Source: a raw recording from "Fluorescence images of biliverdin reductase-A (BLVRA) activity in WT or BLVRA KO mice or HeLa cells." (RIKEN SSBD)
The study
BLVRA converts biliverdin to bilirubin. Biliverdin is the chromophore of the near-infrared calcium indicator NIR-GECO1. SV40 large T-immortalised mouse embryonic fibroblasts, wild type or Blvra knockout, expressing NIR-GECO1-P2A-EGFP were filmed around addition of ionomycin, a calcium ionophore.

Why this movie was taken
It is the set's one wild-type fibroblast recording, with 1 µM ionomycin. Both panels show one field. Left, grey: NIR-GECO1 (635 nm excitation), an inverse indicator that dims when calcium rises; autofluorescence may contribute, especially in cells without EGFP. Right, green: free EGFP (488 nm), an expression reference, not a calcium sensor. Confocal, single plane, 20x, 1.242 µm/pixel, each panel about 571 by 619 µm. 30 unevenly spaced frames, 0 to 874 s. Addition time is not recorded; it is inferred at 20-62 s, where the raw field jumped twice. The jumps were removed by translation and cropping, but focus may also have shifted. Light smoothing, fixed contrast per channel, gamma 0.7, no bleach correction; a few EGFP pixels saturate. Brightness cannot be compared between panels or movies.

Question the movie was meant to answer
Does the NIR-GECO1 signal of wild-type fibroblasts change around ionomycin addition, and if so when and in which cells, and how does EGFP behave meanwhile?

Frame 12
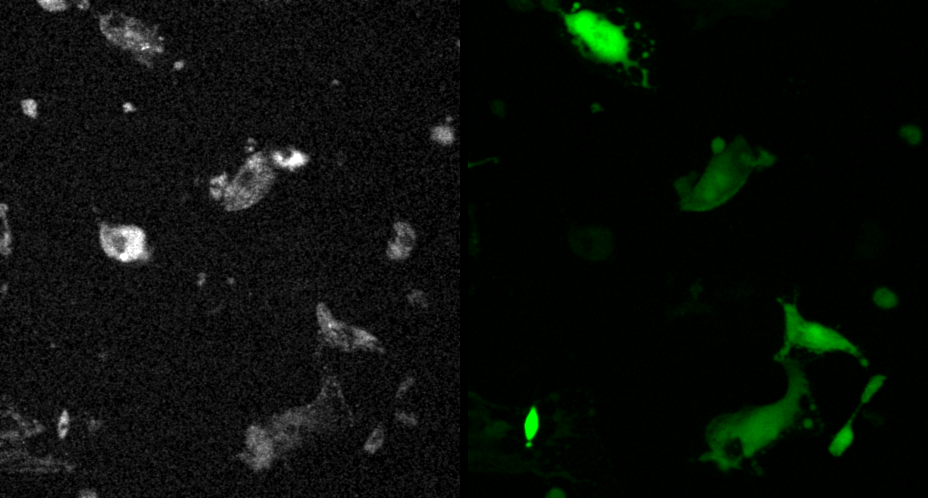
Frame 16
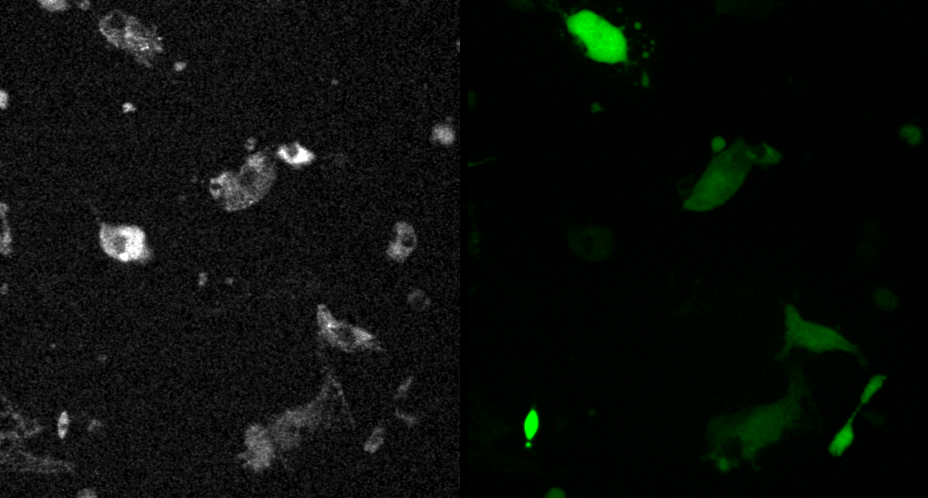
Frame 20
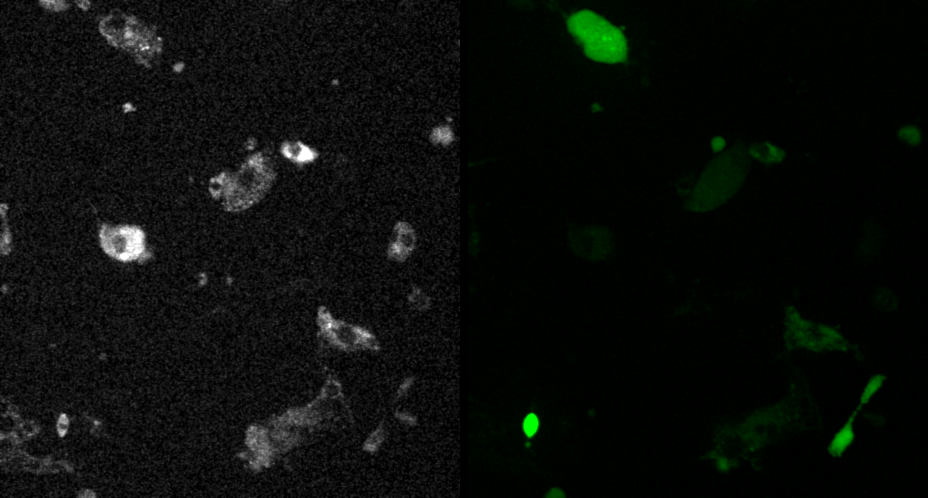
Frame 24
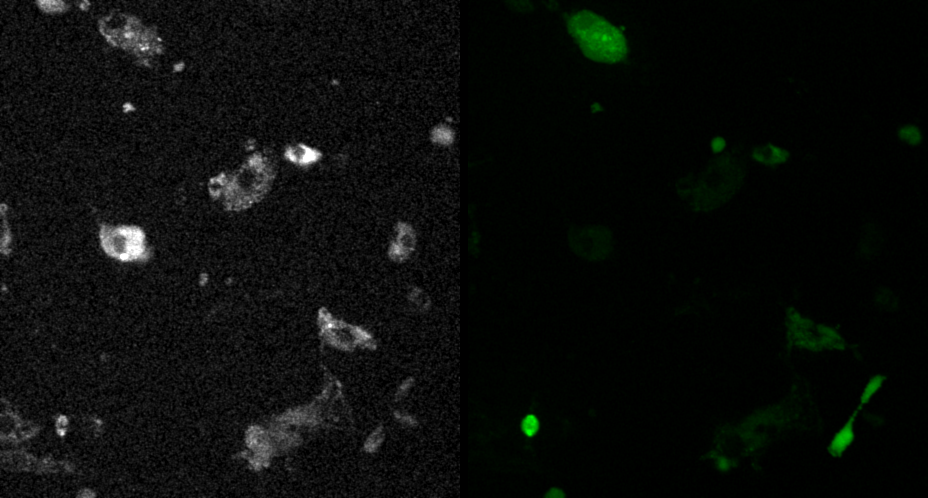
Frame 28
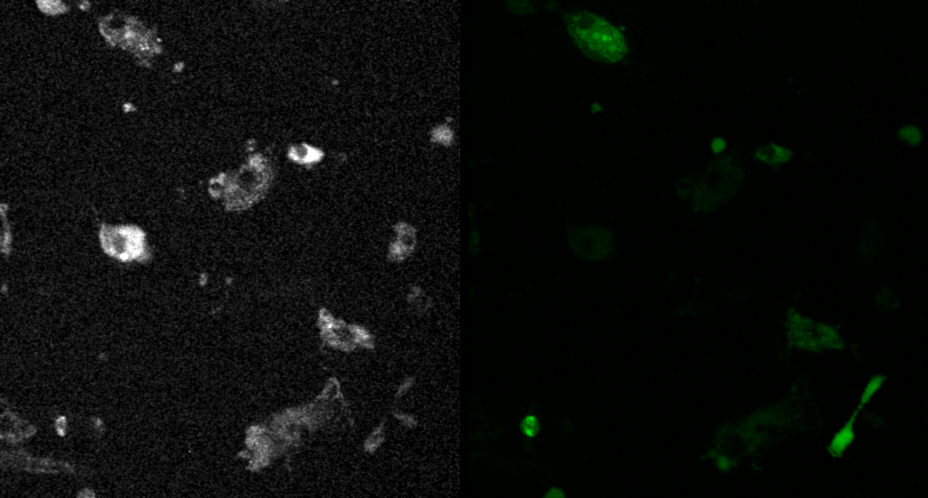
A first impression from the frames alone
Cytosolic EGFP leaves cell by cell, minutes apart, within 15 minutes of a low ionophore dose. Seen: the two small central cells fade first, then the triangular, branched and small round cells, then the central and upper cells, and last the former spindle cell. The two-bodied cell beside early leakers stays bright, so bleaching and focus fit poorly, and the order does not sweep across the field. The compact, very bright spindle cell leaks late and thin or small cells early. Inference: cell thickness, surface-to-volume ratio, calcium load or membrane repair may set the time of failure. Saturation may hide early loss in the brightest cells. Such fast permeabilisation at 1 µM is surprising for ionomycin, so illumination, serum-free medium or solvent could contribute.

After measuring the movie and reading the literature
Ionophore-treated fibroblasts spill their EGFP, one by one
In one movie of mouse fibroblasts given a calcium ionophore, 10 of 16 measured green cells or cell-like objects lost their free fluorescent protein at different times over about ten minutes, visible clouds of it appeared in the medium beside the brightest leakers, and one cell seems to have leaked a quarter, paused, and then leaked until empty.

No dye, vehicle, calcium-free or no-light control and no second movie exist, so cause and mechanism are untested. What is seen is this: in one field, 10 of 16 EGFP-positive objects lost most of their EGFP, one after another.

Half-loss ran from 238 s in two small cells, through 310-368 s and 497 s, to about 566 and 681 s in the upper and former spindle cells, whose times are upper bounds because they saturate. Six objects kept 92-101%, ruling out bleaching or whole-field defocus as the main cause. The two-bodied cell is therefore not the sole exception, and its unchanging shape leaves open that it was already dead.

The strongest evidence is outside the cells. Green clouds form and disperse beside three leakers, the triangular, large and upper cells, and probably the spindle. They exceed every one of 105 empty control sites (highest 0.50 units against 0.93-1.85) and grow while the cell dims, so glare does not explain them. The other six leakers show no cloud of their own or only a marginal one. Four of six non-leakers are clean; one lies near another cell's cloud and one, at the bottom edge, is unexplained. Escape is thus shown for three cells and inferred for seven.

One of ten leakers appears to have leaked twice. The triangular cell's core fell from 102 to 77% at 104-124 s with its own cloud, stayed at 74-78% until 281 s, then emptied. Four larger cells changed by -3 to +4 points, but a small neighbour dipped 14 and partly recovered, and the pause search gave two cloudless hits elsewhere. Brief resealing is about even odds, and dish movement could have made the first tear.

Later loss goes with larger total EGFP (rho 0.81) and area (0.69), not with position, but n=10 and these are confounded. All 10 sampled edge beads emptied before their bodies. Against a simple rule, the compact spindle is last and the bright triangular cell leaks first. NIR does not independently confirm leakage: in the central cell most of the nuclear NIR drop precedes EGFP loss.

Methods list 10% serum and imply about 0.005% solvent, so neither suggestion from the first reader gains support. The matching paper, PMC10511041, images at 1 min and the passages read do not report the loss. EGFP-normalised ratios taken later in this movie would mislead.

The nearest study opened, PMC12338662, found synchronised permeabilisation at 20-30 min in 10 uM ionomycin with no recovery. Ionophore injury and protein-loss readouts are known; the staggered, faster course and one possible pause are what remain.

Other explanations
Bleaching as main cause: <0.01; six objects keep 92-101% and onsets are minutes apart.
Focus or rounding out of plane as main cause: about 0.02 for the three clear cloud cells, about 0.08 for those without. It probably adds to the slow pre-onset decline (large core 103 to 84 before its main loss; two-bodied 104 to 90).
EGFP quenching by acidification: cannot make an external cloud; about 0.01 for cloud cells, about 0.05 for others.
Injury by light, dish movement or a concentrated bolus rather than well-mixed ionomycin: not excluded, 0.2. The early triangular-cell leak follows the field jumps (20-62 s) by less than a minute.
Solvent: 20 mM stock means about 0.005% DMSO; very unlikely. Serum-free medium: not supported, Methods list FluoroBrite with 10% serum, though the sentence follows HeLa transfection and may not cover this run.
Mechanisms (NINJ1, calpain, bleb rupture): cannot be separated.
Two-bodied cell as a resistant live cell: uncertain. It hardly changes shape (IoU 0.80) and its NIR barely dims, so it may be dead, fixed in place or unresponsive.

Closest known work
Nearest: PMC12338662 (opened, passages). Endothelial cells in 10 uM ionomycin. Same: ionomycin makes most cells permeable, with vesicle shedding and blebbing. Differs: FM1-43 dye entry, synchronised at 20-30 min, and 0% recovery after an hour. Left as new here: staggered escape of a free protein at about 3-11 min at a nominal tenth of the dose, and one possible pause.
PMC5682879 (opened, passages): single macrophages in pyroptosis lose cytosolic GFP 4-5 min after dye entry. Same readout, different trigger, with dye.
PMC10987646 (opened, passages): NINJ1 drives rupture and cytosolic protein release in ferroptotic macrophages and fibroblasts, downstream of calcium influx. Different trigger, much slower.
PMC3918691 (opened, passages): 300 nM ionomycin disrupts actin within 10 min and sheds microparticles within 50 s in lymphoma cells; like the beading, no protein escape shown in the passages read.
PMC8090859 (opened, passages): calcium both triggers membrane repair and, in overload, impairs it; a frame for the pause, not the same experiment.
PMC5487341 (opened, passages): ionomycin did not affect calcein in cardiomyocytes; a contrast.
PMC11633230 (opened, passages): a bacterial effector causes blebbing and dye entry; distant.

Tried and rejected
NIR as independent proof of leakage: rejected on re-check. In the central cell nuclear-region NIR falls 162 to 91 at 242-281 s, when EGFP there is 203 to 193 and only halves near 500 s, so most of that drop precedes the leak and fits reshaping or calcium. In the triangular nucleus NIR declines gradually, 190 to 86 by 201 s.
Whole-cell NIR as a calcium trace during leakage: perinuclear NIR rises, and NIR-bright objects drift through. A NIR fall in the small round cell (86 to 45%, 167-201 s) before its main loss was not resolved between calcium and focus.
Ghost EGFP as autofluorescence: correlation with NIR mixed, 0.70 to -0.12.
Finding one tear from gradients: half-loss nearly uniform within bodies.
Could processing make it? Translation, cropping, fixed contrast and gamma cannot produce cell-specific loss. Smoothing or glare cannot give a halo that grows while its cell dims. The clouds are faint (0.9-1.9 of 1000 linearised units, from 8-bit data near the black level), baseline wanders by a few tenths, hence the 105-site null. Clipping hides early loss in two cells. Single-plane imaging gives no mass balance. Later literature searching was blocked by quota.

